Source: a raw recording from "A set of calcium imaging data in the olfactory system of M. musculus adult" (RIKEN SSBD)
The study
In vivo two-photon GCaMP imaging of the adult mouse olfactory system, from sensory neurons to mitral/tufted cells, comparing activity during nasal airflow and during odors at several dilutions.

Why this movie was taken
It is one trial of a concentration series with ethyl hexanoate, amyl acetate and blank trials. The mouse is tracheotomized, with artificial sniffing at one cycle per 0.6 s (inferred). Odor and dilution, ethyl hexanoate 1:8100, are inferred from the file label. The indicator is GCaMP3 in the olfactory bulb; mitral/tufted dendrites in glomeruli are inferred, and no structure is labelled. Both panels show the same 509 x 24 µm strip, 0.66 µm per displayed pixel. Top: fluorescence (gray). Bottom: dF/F against the 48-53 s mean, 4 µm blur: black no change, red +30%, yellow +80%, white +150% or more, blue -25%, cyan -50%. There are 207 frames, 0.106 s apart, each the mean of 3 scans, covering 48.0-69.8 s of a 73 s recording. Stimulus times are not recorded; onset near 55 s is inferred from other trials and may not apply exactly. Motion, bleaching and detector offset are uncorrected, so movement or focus drift can appear as colour.

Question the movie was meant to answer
Does fluorescence in this strip change around the presumed odor period, where, when and in which direction, and does it follow the sniff cycle?

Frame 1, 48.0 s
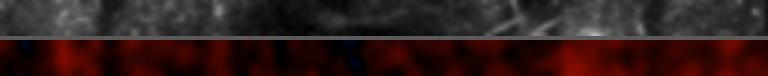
The strip crosses the input layer of the olfactory bulb, where sensory axons carrying the same odorant receptor converge on a glomerulus and release glutamate onto mitral and tufted cell dendrites. Calcium entering those dendrites during depolarization and spiking brightens GCaMP3, while periglomerular and short-axon cells shape the response, partly through inhibition. The mottled neuropil patches separated by dim gaps are probably dendritic tufts of several glomeruli. The thin, crossing processes beside the brightest patch look like dendrites, and the dim central stretch, with one faint elongated process, is probably poor in labelled tufts.

Artificial sniffing draws air through the nose about every 0.6 s, and in other work airflow alone can drive sensory neurons, partly mechanically. Dilute ethyl hexanoate should therefore test whether an odor adds to, reshapes or suppresses an already rhythmic input.

The tissue is now in the presumed pre-odor period. Fluorescence sits slightly above its 48–53 s mean in much of the neuropil, most clearly around the patch beside the crossing dendrites and in another near the opposite end. This could be the high phase of a sniff-driven calcium cycle, but bleaching or focus drift could also raise the first frame, and one frame cannot separate them.

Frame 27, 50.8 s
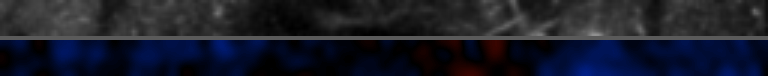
The glomerular neuropil rises and falls about every 0.6 s around its resting level, at the expected sniff rate and without any odor. Most patches are high near 48.0, 48.6, 49.2, 49.8 and 50.4 s and low between, swinging by roughly 5-10% around their mean. The repeated recovery argues against bleaching as the reason the first frame was high.

Shared airflow probably drives many sensory axons rhythmically, with mitral/tufted calcium falling between inputs; in other work about half of all glomeruli respond to airflow alone (reviewed in PMC13116878). The glomeruli do not move in exact step. The stretch before the crossing dendrites and the dim central stretch lead, the bright-spot and far-end patches follow by about 0.1 s, and the patch beside the dendrites comes last, about 0.14 s behind the leaders. The tissue is caught in that sequence now: most patches are 4-8% low while the neuropil just before the dendrites has already begun its next rise.

Such staggered timing is what receptor-specific sniff phases would give. The processes hold their lateral position, and a single movement of the whole tissue would not readily produce this order, though movement in depth cannot be excluded. Before the presumed odor, this is a rhythmic baseline, not suppression.

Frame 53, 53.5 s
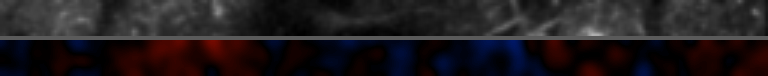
The glomerular neuropil keeps its sniff-paced rhythm before the presumed odor, with no sustained gain or loss. Most patches are high near 51.0, 51.6, 52.1, 52.8 and 53.4 s, one sniff cycle apart, and fall below their mean between. Now the patch with the bright spot is just past a high while the stretch before the crossing dendrites is already slightly low.

The patches keep the same order in each cycle. The stretch before the dendrites leads, the bright-spot patch follows about 0.08 s later, and the patch beside the dendrites lags by about 0.14 s. At 52.3 s that late patch is still about 10% high while its neighbours have fallen. A fixed order over several cycles is hard to explain as noise and suits glomeruli responding at different sniff phases; glomerulus-specific timing of glutamate input relative to inhalation has been reported in other work (PMC8059884).

The dim central stretch takes part fully and reaches its highs earlier than the patches on either side, so simple glow from those neighbours does not explain it. It probably contains, or lies above or below, neuropil with its own airflow drive.

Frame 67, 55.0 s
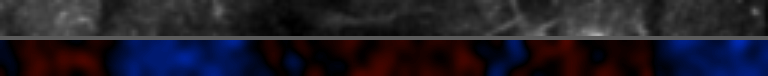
Two glomeruli break from the sniff rhythm at 55.0 s, the inferred onset. Until then the neuropil keeps swinging every 0.6 s, with most patches high at 53.9 and 54.6 s and low at 53.7, 54.25 and 54.9 s.

Now the bright-spot glomerulus and the one beyond the crossing dendrites are about 12% and 9% low, just when their cycle should be lifting them toward rest. The bright-spot patch falls well outside its normal variation. At the same moment the patch beside the dendrites sits slightly above rest although, as the latest in the cycle, it should still be in its trough, and the patch near the opposite end is also a little higher than its rhythm predicts. These early rises are small, but they suggest that input is already changing in both directions within one frame.

Reversals within about 0.25 s are part of every cycle here, so GCaMP3 follows the 0.6 s rhythm with a shallow ripple. One frame cannot show whether the dip is odor suppression, a change in airflow drive or a missed cycle.

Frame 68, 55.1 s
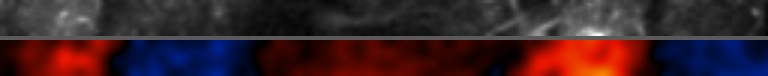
Two probable glomeruli now depolarize sharply, close to the inferred stimulus onset. Within one 0.106 s step, GCaMP3 in the patch beside the crossing dendrites jumps from near rest to an average of about 30%, more at its brightest structure, and the patch near the opposite end climbs to about 16% on average. Both exceed every earlier swing and stop at the dim gaps, so a burst of input to mitral/tufted tufts is likelier than movement of the whole tissue.

The two need not share a cause. The blank trial of this series shows a similar or larger rise at the same time in the patch near the opposite end, but none beside the dendrites. Only the latter is therefore probably the odor's first effect, carried by receptors sensitive enough for a 1:8100 dilution; the former may report a change in airflow or stimulus delivery.

The bright-spot and far-end glomeruli stay about 9-13% low, now clearly off their usual cycle. Their dip and the first lift beside the dendrites both appeared at 55.0 s, too close together to order, so inhibition set off by this burst remains possible. The central stretch rises by about 9%, as it does more strongly in the blank. Whether the rise persists or repeats with sniffing is still open.

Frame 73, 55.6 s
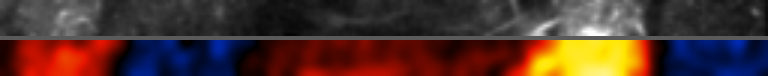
The glomerulus beside the crossing dendrites receives a second, stronger burst of input. Its GCaMP3 signal peaks near 38% at 55.2 s, sags to about 23% by 55.4 s, then climbs within about 0.2 s to roughly 80% above its mean, and about 100% in places, with a sharp edge at the dim gap. The bursts are about one sniff apart. GCaMP3 decay lets the second build on what the first left, but the second step is also larger, so more odor reaching the epithelium, or the indicator's nonlinearity, probably contributes.

The patch near the opposite end dips and recovers at the same times, reaching about 25%, a little above its first peak. Because the blank trial drives it at least as strongly, this is probably airflow or delivery-related input rather than weak odor drive.

The bright-spot glomerulus and the one beyond the dendrites stay about 10-20% low, slightly lowest near 55.4-55.5 s. This outlasts a sniff cycle, unlike any baseline trough. In the blank the bright-spot glomerulus barely dips, so its loss is probably odor suppression, either by inhibition or by reduced receptor input; the far-end one dips in the blank too, more slowly. The central stretch's rise is larger in the blank and so is not evidence of odor input.

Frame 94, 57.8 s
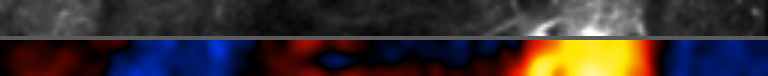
The two responding glomeruli now diverge. The one beside the crossing dendrites pulses with every sniff and builds, with highs of about 91% at 55.7 s, 114% at 56.4, 126% at 56.9 and 129% at 57.5 s, and falls to about 60-80% between. Receptor input arriving each sniff and summing on GCaMP3 decay explains both the steps and the growth, which has nearly stopped by the last high. This patch also peaks earlier in the sniff than before odor: its lag behind the stretch before the dendrites has shrunk from about 0.14 s toward 0.06 s, as if odor made these tufts fire sooner.

The glomerulus near the opposite end pulses too, but its highs run down from about 27% at 56.4 s to 18% at 57.5 s, and it is near 9% in the present trough. The blank shows the same rise and run-down, so adaptation to airflow or to stimulus delivery fits better than odor inhibition of a weakly driven glomerulus.

The bright-spot and far-end glomeruli stay low for over 2 s but still lift toward rest at each sniff high, so a tonic offset sits beneath a surviving rhythm. The central stretch drifts back toward rest. The faint process within it dims below its surroundings; it brightens in the blank and dims again with stronger ethyl hexanoate, so real calcium loss there is possible, not only displacement.

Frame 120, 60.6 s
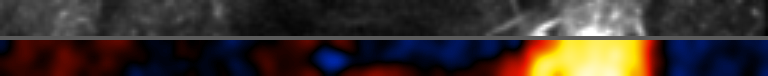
The strongly driven glomerulus beside the crossing dendrites still receives a burst with every sniff, but its response has stopped building and is slowly declining. Its GCaMP3 highs are about 125% near 58.1 and 58.7 s, 121% at 59.3, 118% at 59.9 and 112% at 60.5 s, 0.6 s apart, with lows of about 76-83% between. The swing of roughly 20% either side of the plateau is some four times its pre-odor ripple, and no neighbour shows it, so this is rhythmic odor input rather than movement. Mild receptor adaptation or growing local inhibition could explain the gentle decline.

The weaker responder near the opposite end follows the sniff while its highs run down steadily, from about 14% at 58.2 and 58.7 s to 7-9% from 59.3 s on. That is true adaptation or withdrawal of drive, not just troughs, and the blank declines in the same way.

The bright-spot glomerulus dips by 10-15% in each trough but comes back to about rest at the highs near 60.0 and 60.5 s, so its suppression is easing even while the odor response continues. The far-end glomerulus stays about 5-12% low throughout. The blank shows a similar far-end offset, so little of it can be credited to this odor.

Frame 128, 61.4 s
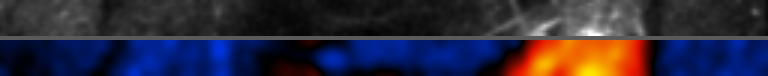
The strongly driven glomerulus beside the crossing dendrites goes through one more input cycle, then loses much of its calcium signal. Its GCaMP3 falls from about 112% above its mean near 60.5 s to 66% at 60.8 s, recovers to about 96% at 61.0-61.1 s, then drops to about 50% by 61.4 s, below every trough since 55.6 s. The last high is weaker than those before it, and the interval is again about 0.6 s, as expected for drive locked to the sniff.

The weaker responder near the opposite end follows the same cycle and ends slightly below rest. The bright-spot glomerulus dims most at its spot, and the central stretch falls too. The signal halves within about 0.4 s, only somewhat more than the falls already seen between sniffs, so calcium decline with GCaMP3 following it can account for the loss without depth movement.

This may be a deep trough between sniffs or the start of odor offset; a missing rebound would favour offset. The far-end glomerulus is still about 12% low, so its offset has not lifted.

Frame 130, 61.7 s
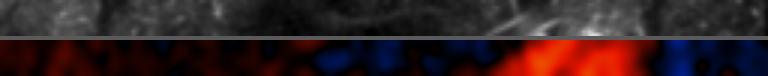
The odor drive to the glomerulus beside the crossing dendrites is probably ending. Its GCaMP3 signal falls step by step, from about 50% above its mean at 61.4 s to about 26% at 61.7 s. After highs near 60.5 and 61.1 s, another sniff-locked rise was due about now, and it is missing. The smooth fall fits calcium clearing from mitral/tufted tufts and GCaMP3 releasing it without fresh receptor input.

Meanwhile the bright-spot glomerulus climbs from about 15% low, and 20% at its spot, to rest or just above, and the weaker responder near the opposite end rises to about 5% above rest. Because neighbours brighten as the main responder dims, shared movement cannot explain its continuing loss. Airflow-driven input probably persists without odor, and suppression may be lifting from the bright-spot glomerulus, though it also neared rest on earlier highs. The far-end glomerulus recovers only partly. Whether these levels hold through the next cycle will separate release from suppression from another shared upswing.

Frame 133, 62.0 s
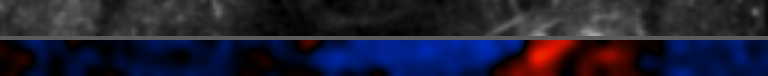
The strongly driven glomerulus beside the crossing dendrites gets no fresh burst, and its calcium runs down almost to rest, which strengthens the case for odor offset. Its GCaMP3 signal falls from about 26% above its mean at 61.7 s to about 7% by 62.0 s. An oblique band next to the dendrites, which rose with the odor response, keeps about 20-30%. Calcium may be clearing more slowly there, or the tissue may be slightly displaced.

The weaker responder and the bright-spot glomerulus peak at 61.7-61.8 s, about 0.6-0.7 s after the last shared high, then slip slightly below rest. Sniffing therefore probably continues without effective odor. The bright-spot rise did not hold, so it was mainly that shared upswing; release from suppression remains unresolved. The far-end glomerulus also nears rest, then dims again.

The central stretch falls to about 10-15% low. The blank shows a comparable fall at this time, so the cause is probably a change in airflow or stimulus delivery rather than odor offset or lost glow from the main responder.

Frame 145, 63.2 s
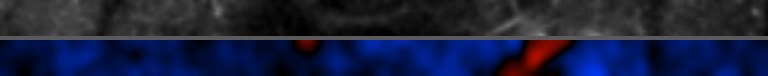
The glomerulus beside the crossing dendrites passes through rest and undershoots, with its GCaMP3 signal near baseline by 62.2 s and about 14% below it by 63.2 s, more at its brightest structure. With no fresh burst for two more cycles, odor drive has very probably ended. The undershoot could reflect receptor adaptation, lingering inhibition or afterhyperpolarization removing its resting airflow drive. At 62.8-63.0 s it stays low while the bright-spot glomerulus is slightly above rest, so uniform dimming is not enough. The undershoot is deepest where the odor response was strongest, it has the same pattern after stronger ethyl hexanoate, and it is absent in the blank, all of which favours a true after-effect over drift.

The oblique band remains raised by about 10-25% with fixed shape while its surroundings fall. It too returns after stronger ethyl hexanoate but not in the blank, and the tissue stays aligned to within about 0.3 µm, so calcium outlasting the odor in a process or cell beside this glomerulus is likelier than displacement.

Much of the tissue dips at 62.0, 62.6 and 63.2 s, continuing the 0.6 s rhythm. Between dips, the bright-spot glomerulus slightly exceeds rest twice, consistent with suppression lifting; the far-end one only approaches it.

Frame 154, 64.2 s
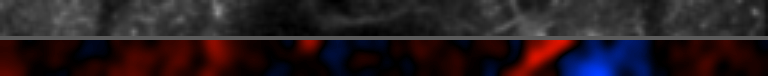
The other glomeruli have returned to rhythmic activity around rest, while the one that responded most to the odor remains depressed. Much of the neuropil recovers by 63.5-63.6 s, falls together at 63.9 s and is high again at 64.1-64.2 s. With the earlier dip at 63.2 s, this extends the 0.6 s rhythm, so sniff-driven input continues after odor.

The bright-spot glomerulus now reaches about 6-7% above rest on both highs, and about 12% at its spot, the same as before odor, so its suppression has lifted without rebound. The far-end one reaches only slightly above rest by 64.2 s.

The former main responder stays about 11-16% low through both shared highs, ending sharply at the dim gap. Its sniff ripple has also shrunk to less than half its pre-odor size, although its neighbours keep theirs. A glomerulus that has just been strongly driven therefore seems to pass on less airflow input, as expected for adapted receptors; in other work, glomerular habituation after a 30 s odor was traced to the sensory neurons (PMC4585128). Lingering inhibition or afterhyperpolarization remains possible. A simple shift of the tissue would not obviously weaken the rhythm in one glomerulus alone.

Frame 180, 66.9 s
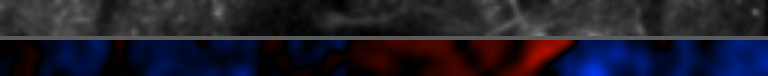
The olfactory bulb stays in its post-odor state: most glomeruli follow the sniff around rest, and the former main responder remains depressed about 5 s after its drive ended. The weaker responder and the bright-spot glomerulus are high near 64.2, 64.7, 65.4, 65.9 and 66.5 s and low between, including now, so the rhythm keeps its 0.6 s period and close to its pre-odor size.

The former responder sits about 7-15% low, with its brightest structure near 25% low. It nears rest only in parts at 66.0-66.5 s, and its ripple is still less than half its earlier size. Such persistence suits slow receptor adaptation. The oblique band beside it also persists, with its shape unchanged.

The far-end glomerulus peaks only 2-4% above rest on recent highs and is about 8% low now, a slightly lowered mean that the blank trial also shows. The stretch before the dendrites is already about 5% up while other patches are low. It has led the rhythm throughout, so this is its next sniff rise starting first rather than a sign of depth drift.

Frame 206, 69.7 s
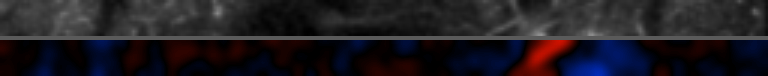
The bulb ends the trial with a sniff-paced baseline and no second odor-like response, about 8 s after drive to the main responder ended. Most neuropil is high near 67.2, 67.7, 68.4, 69.0 and 69.5 s, low between, and near rest at 69.7 s as the next fall begins. Airflow-driven input probably continues. The stretch before the dendrites and the central one with the faint process still lead, rising at 66.9 and 68.8 s while the bright-spot glomerulus is low. The same order was present before odor, so it is a stable property of these glomeruli rather than a late drift in depth.

The former main responder comes within 2-4% of rest at 67.2-67.4 s but sinks again to about 8-13% low by 69.7 s. Its brightest structure and the neighbouring raised band keep their shapes. An after-effect of strong drive that lasts many seconds, such as slow receptor adaptation, remains the likelier explanation, with small depth drift still possible.

The far-end glomerulus reaches about 3-6% above rest on its highs from 67.7 s, close to its pre-odor highs, so its odor-period offset has lifted; its dips are ordinary sniff troughs.

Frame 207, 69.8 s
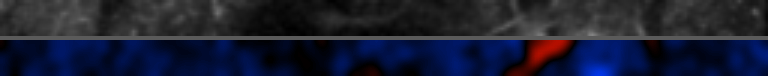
The bulb ends the recording in another shared sniff trough, not a new odor effect. Within one 0.106 s step, most of the neuropil falls from near rest to about 5-8% below its mean, and the central stretch falls with it. The previous low was at 69.2-69.3 s, so the spacing of about 0.6 s fits the sniff rhythm. Falls of this size and speed ended every sniff high before the odor too, so no extra tissue movement is needed to explain this one, although some cannot be excluded.

The odor response looked different: it was confined mainly to one glomerulus, built over successive sniffs and ran down after about 61 s. That former main responder is already low and deepens little now, in keeping with its weakened sniff ripple, while the low brightest structure and the oblique band beside it persist. This again favours a lasting local after-effect, such as receptor adaptation, over a shift of the whole tissue. The far-end glomerulus dips with everything else, so its low value here is not evidence of renewed suppression.

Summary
In the olfactory bulb, sensory axons carrying one receptor type converge on a glomerulus and excite mitral/tufted dendrites, whose calcium GCaMP3 reports, while local interneurons can inhibit them. From 48 to 55 s, the whole strip pulsed every 0.6 s by about 5-10%, each patch at its own point in the cycle, as expected for airflow-driven input. At 55.0-55.1 s the glomerulus beside the crossing dendrites began a strong response. It stepped up with each sniff to about 82% above its mean by 55.6 s and 129% by 57.5 s, then pulsed between roughly 80% and 120% with a slow decline. The patch near the opposite end rose to about 27% and ran down to 7-9%, but the blank trial shows the same. The bright-spot glomerulus fell below rest, probably suppressed by odor; the far-end one fell too, but also in the blank. After a last high at 61.1 s, the main responder ran down to rest by about 62.2 s and undershot by 63.2 s. It then stayed mostly 5-15% low until 69.8 s with a weakened sniff ripple, while the others pulsed around rest.

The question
Fluorescence clearly changes around the presumed odor period. It rises strongly beside the crossing dendrites from 55.1 s and runs down after 61.1 s. The same glomerulus responds to stronger ethyl hexanoate but not to the blank or to amyl acetate, so this rise is odor-specific. The bright-spot glomerulus decreases, about 7% low on average here and 11% with stronger ethyl hexanoate, but not in the blank. The weak rise near the opposite end, the small rise in the central stretch and most of the far-end dip occur in the blank as well, so they probably reflect airflow or stimulus delivery. The signal does follow a sniff-paced cycle: a 0.6 s rhythm runs before, during and after odor, and the main responder's swing grows about fourfold during odor. A fixed order of peaks spread over about 0.14 s, repeated in every trial examined, argues against movement of the whole tissue. Neither airflow nor stimulus times were recorded, there is only one blank, and depth movement is uncorrected.

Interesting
1. The main responder changed its timing as well as its size. Before odor it peaked about 0.14 s after the stretch before the dendrites; during odor the lag was about 0.06 s, and the stronger trial repeated this. Odor may therefore be written in sniff phase as well as amplitude. I am fairly confident of the shift, less of its cause, because a larger response can change the shape of the calcium signal. Faster imaging with recorded airflow, of sensory axons and mitral/tufted dendrites together, would test it.

2. The bright-spot glomerulus was suppressed while its rhythm survived, and it recovered partly before the odor response ended. Lateral inhibition could sharpen contrast in this way, but in other work suppressed calcium in mitral/tufted cells was nearly always matched by suppressed glutamate input (PMC8059884), so reduced receptor drive is a strong alternative. My confidence in the suppression is good, and in the cause low. Glutamate imaging, or silencing of periglomerular or short-axon cells, would separate the two.

3. The main responder stayed below its pre-odor level for at least 7 s and its sniff ripple fell to less than half. Stronger ethyl hexanoate gave the same pattern, amyl acetate left a similar after-effect in the bright-spot glomerulus that it excited, and the blank gave none. The after-effect thus follows whichever glomerulus was driven, which favours receptor adaptation, lingering inhibition or afterhyperpolarization over displacement. An oblique band beside it stayed raised, perhaps calcium persisting in a neighbouring process. My confidence is moderate. A second odor pulse at varied delays, with direct stimulation of the olfactory nerve for comparison, would tell receptor adaptation from bulb inhibition.

